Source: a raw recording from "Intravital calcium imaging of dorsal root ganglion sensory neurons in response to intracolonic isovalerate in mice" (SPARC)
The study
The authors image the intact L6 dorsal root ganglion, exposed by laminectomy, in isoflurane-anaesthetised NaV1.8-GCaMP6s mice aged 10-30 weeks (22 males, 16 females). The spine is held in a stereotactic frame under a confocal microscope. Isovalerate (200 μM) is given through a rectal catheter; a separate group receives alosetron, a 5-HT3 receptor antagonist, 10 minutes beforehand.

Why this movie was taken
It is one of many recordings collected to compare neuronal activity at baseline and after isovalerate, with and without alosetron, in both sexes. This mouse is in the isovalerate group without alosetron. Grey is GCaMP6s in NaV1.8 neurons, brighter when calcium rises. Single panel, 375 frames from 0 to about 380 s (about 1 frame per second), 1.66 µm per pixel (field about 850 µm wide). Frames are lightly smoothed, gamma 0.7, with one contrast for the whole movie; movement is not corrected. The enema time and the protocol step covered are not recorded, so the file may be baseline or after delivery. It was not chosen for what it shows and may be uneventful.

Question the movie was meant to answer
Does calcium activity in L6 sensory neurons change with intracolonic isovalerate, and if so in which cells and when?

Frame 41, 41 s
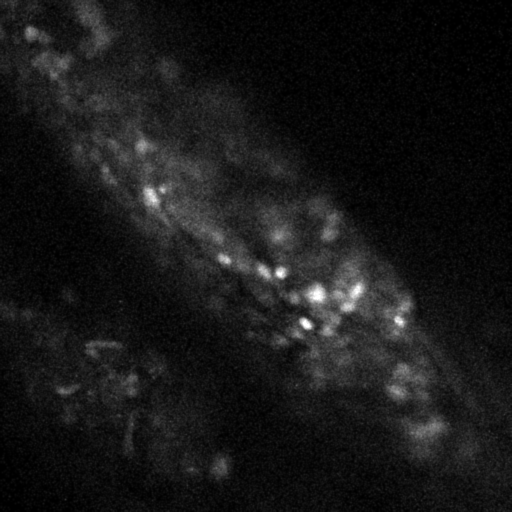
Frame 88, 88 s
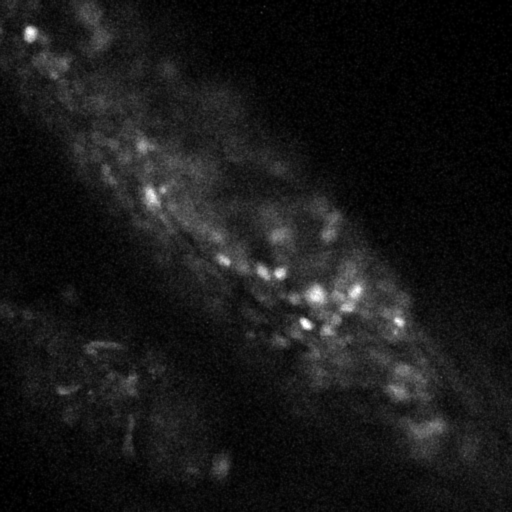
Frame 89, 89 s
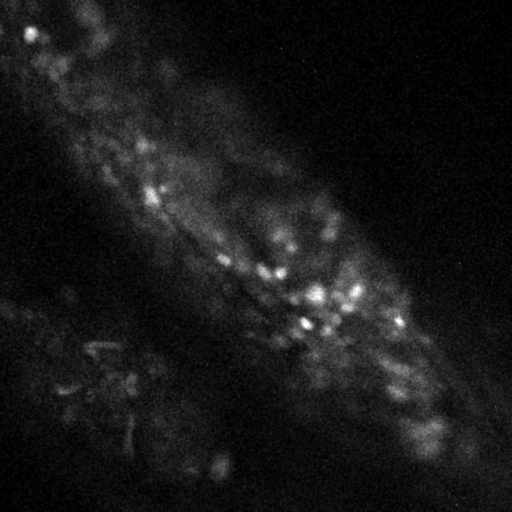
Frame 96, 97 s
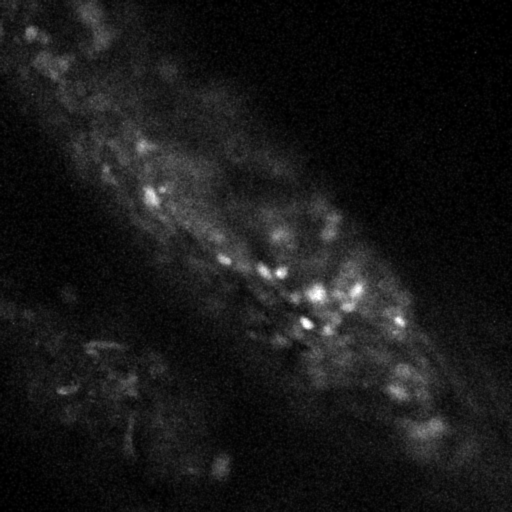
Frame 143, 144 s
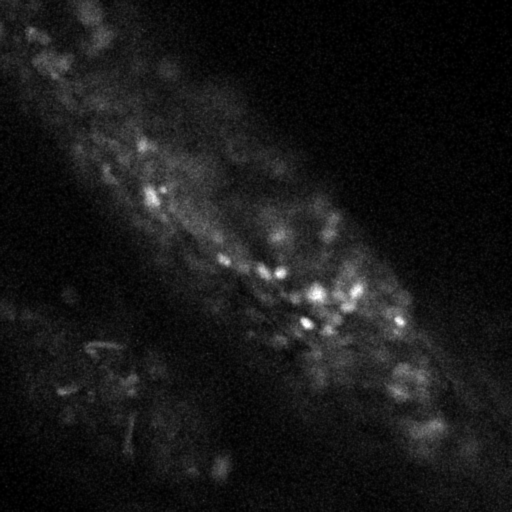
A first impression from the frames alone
Single near-synchronous volley in scattered, otherwise mostly silent neurons. Seen: between 88 and 89 s several separate dim somata brighten in the same frame, three of them roughly two- to threefold. Bright somata between them stay level and the tissue barely moves; most peak by 90 s and fade over several seconds. Most of these cells do not fire again. Established: spikes entering a soma raise GCaMP6s within a frame or two. Inference: a brief shared peripheral stimulus (bowel or bladder contraction, muscle twitch, fluid or catheter movement) or, less likely, coupling between cells. The wide spread with silent cells in between favours a common target over spread from neighbour to neighbour. It is the only clear group event, so it is the best candidate time for an unrecorded stimulus.

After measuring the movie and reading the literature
Scattered sensory neurons flash once together
In the sensory ganglion of an anaesthetised mouse, five scattered nerve cells out of roughly 150 visible ones brightened within about a second of each other, and eight or more did the same once in another mouse, perhaps because something brief stimulated them all, but the cause was not recorded.

What made these cells fire cannot be tested here: there is no enema time, organ pressure, muscle recording or baseline label. What can be said is that the joint firing is real and rare.

Between frames 88 and 89, five scattered somata brightened together, out of about 148 automatically marked visible somata; only one of the other 143 also stepped, and it adjoins a responder. The step is equally plain in unregistered frames without added smoothing, so registration, averaging and excerpting did not create it. Three cells peaked at 2.7- to 3.8-fold, one near 2-fold, one at 1.6-fold. It was the largest step of the recording in all five; they lie 77 to 405 µm apart, and the four measured fell by half in two or three frames. Steady spots, tissue correlation and displacement stayed ordinary, which argues against a depth jolt. Three of the five never step again, one has two tiny events, and the lower deep soma fires strongly twice more. Fainter candidates rise late and are not counted.

Coincidence is unlikely but not excluded by this movie alone: shuffle p is 0.014 at the strict threshold (4 of 17 active sites) and 0.002 at a looser one chosen afterwards (5 of 22). Correcting the first for six movies gives 0.08. Some cruder counts, by blobs or random spots, do not single out the event.

A stronger case is in one of five other movies: another isovalerate male, where eight cells fire together at frames 204-206, seven of them with no other step, beyond all 1000 shuffles. A female group event is ambiguous, because only one of seven members is otherwise quiet. Three movies show none. Two clear cases in six movies do not establish a sex or drug effect.

My inference, about 60%, is a brief shared external drive: organ contraction, twitch, touch or catheter handling. Colorectal afferents in L6 are sparse and mostly scattered (PMC6513768), and the burst is brief. No twitch was found at onset, and an isovalerate response remains possible. The nearest paper opened, PMC12140901, describes synchronous firing of adjacent neurons after nerve injury, never in sham mice. What is left as new is small: scattered cells, no deliberate nerve injury, unknown stimulus. The record mentions no such events; the probable source paper could not be opened, and review passages about it do not mention synchrony.

Its use is as a candidate time mark, and as a caution that one shared event can make several cells count as responders. Protocol times with colonic pressure and muscle recording would decide.

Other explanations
1) Chemical response to isovalerate near 89 s: about 15%. For: isovalerate group; the record's effect is in males; both clear volleys are in isovalerate males. Against: one brief burst, where staggered, longer recruitment is expected (inference). Needs enema time: cannot be tested.
2) Coupling or cluster firing inside the ganglion (vascular, neuronal, glial): about 12%. For: synchronous groups exist after nerve injury (PMC12140901), and the laminectomy could injure. Against: clusters there are of adjacent cells and were never seen in sham mice in vivo or evoked in normal DRG ex vivo; here 77-405 µm apart. Vessel motion was not measurable.
3) Chance coincidence: about 5%. Shuffle p 0.014 and 0.002; 0.08 if the stricter value is corrected for 6 movies. The second volley (0 of 1000 shuffles) argues separately that such events are real.
4) Depth or lateral jolt: about 3%. Against: steady cells flat, masked correlation unchanged, ordinary displacement, fade over seconds, only 1 of 143 other somata rises.
5) Other, including electrical transient or stray light: about 5%; background does not brighten.

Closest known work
Nearest opened: PMC12140901 (passages): cluster firing in mouse DRG in vivo. Same: several neurons fire together without a logged peripheral stimulus. Differs: nerve-injured, adjacent cells, vessel-triggered, never in sham. What is left as new is modest: a volley of scattered cells in an L6 ganglion with no deliberate nerve injury, in 2 of 6 movies, with the stimulus unknown.
PMC6513768 (passages): ex vivo L6 GCaMP6f; colorectal distension or shear activates sparse, mostly scattered afferents. Same ganglion and layout; differs: applied stimulus. If our event was evoked, this largely covers it.
PMC7991386 (passages): visceral afferent recordings, stimulus-evoked. PMC11017743 (passages): spontaneous activity in L4 DRG; says imaging allows study of coordinated firing; no volley in passages read. PMC6625980 (passages): about 4% of DRG cells spontaneously active under anaesthesia. PMC5106201 (passages): evoked responses by modality. PMC13257258 (passages): review of the probable source study. PMC8776619 (original cluster-firing paper): attempted, not open.

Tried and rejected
Measurements against the reading, or uninformative: blob counting did not single out the event (11 at f89, 12 at f73 and f214), as it mixes in slow and rhythmic cells; in the other male, blob counts were also high before the volley (27 at f203, 26 at f199). Random tissue spots showed no excess (3 of 600 at f89, up to 6 elsewhere), since few fall on responders. At f90 the negative-step count was 4 against 4 positive in the strict run; one negative at f89. 3 of 5 other movies lack a volley, and the female event fails the otherwise-silent criterion (1 of 7).
Other: the joint script returned nothing and was replaced by checks. The rhythmic top-left cell rose at f86-87 in its own cycle and was excluded. A 0.6 px jump at f205 in the other male shrank to 0.22 px (p90 0.28) with responders masked; a 0.44 px step follows at f207, after onset. Scan-order timing not attempted. One search hit the limit.

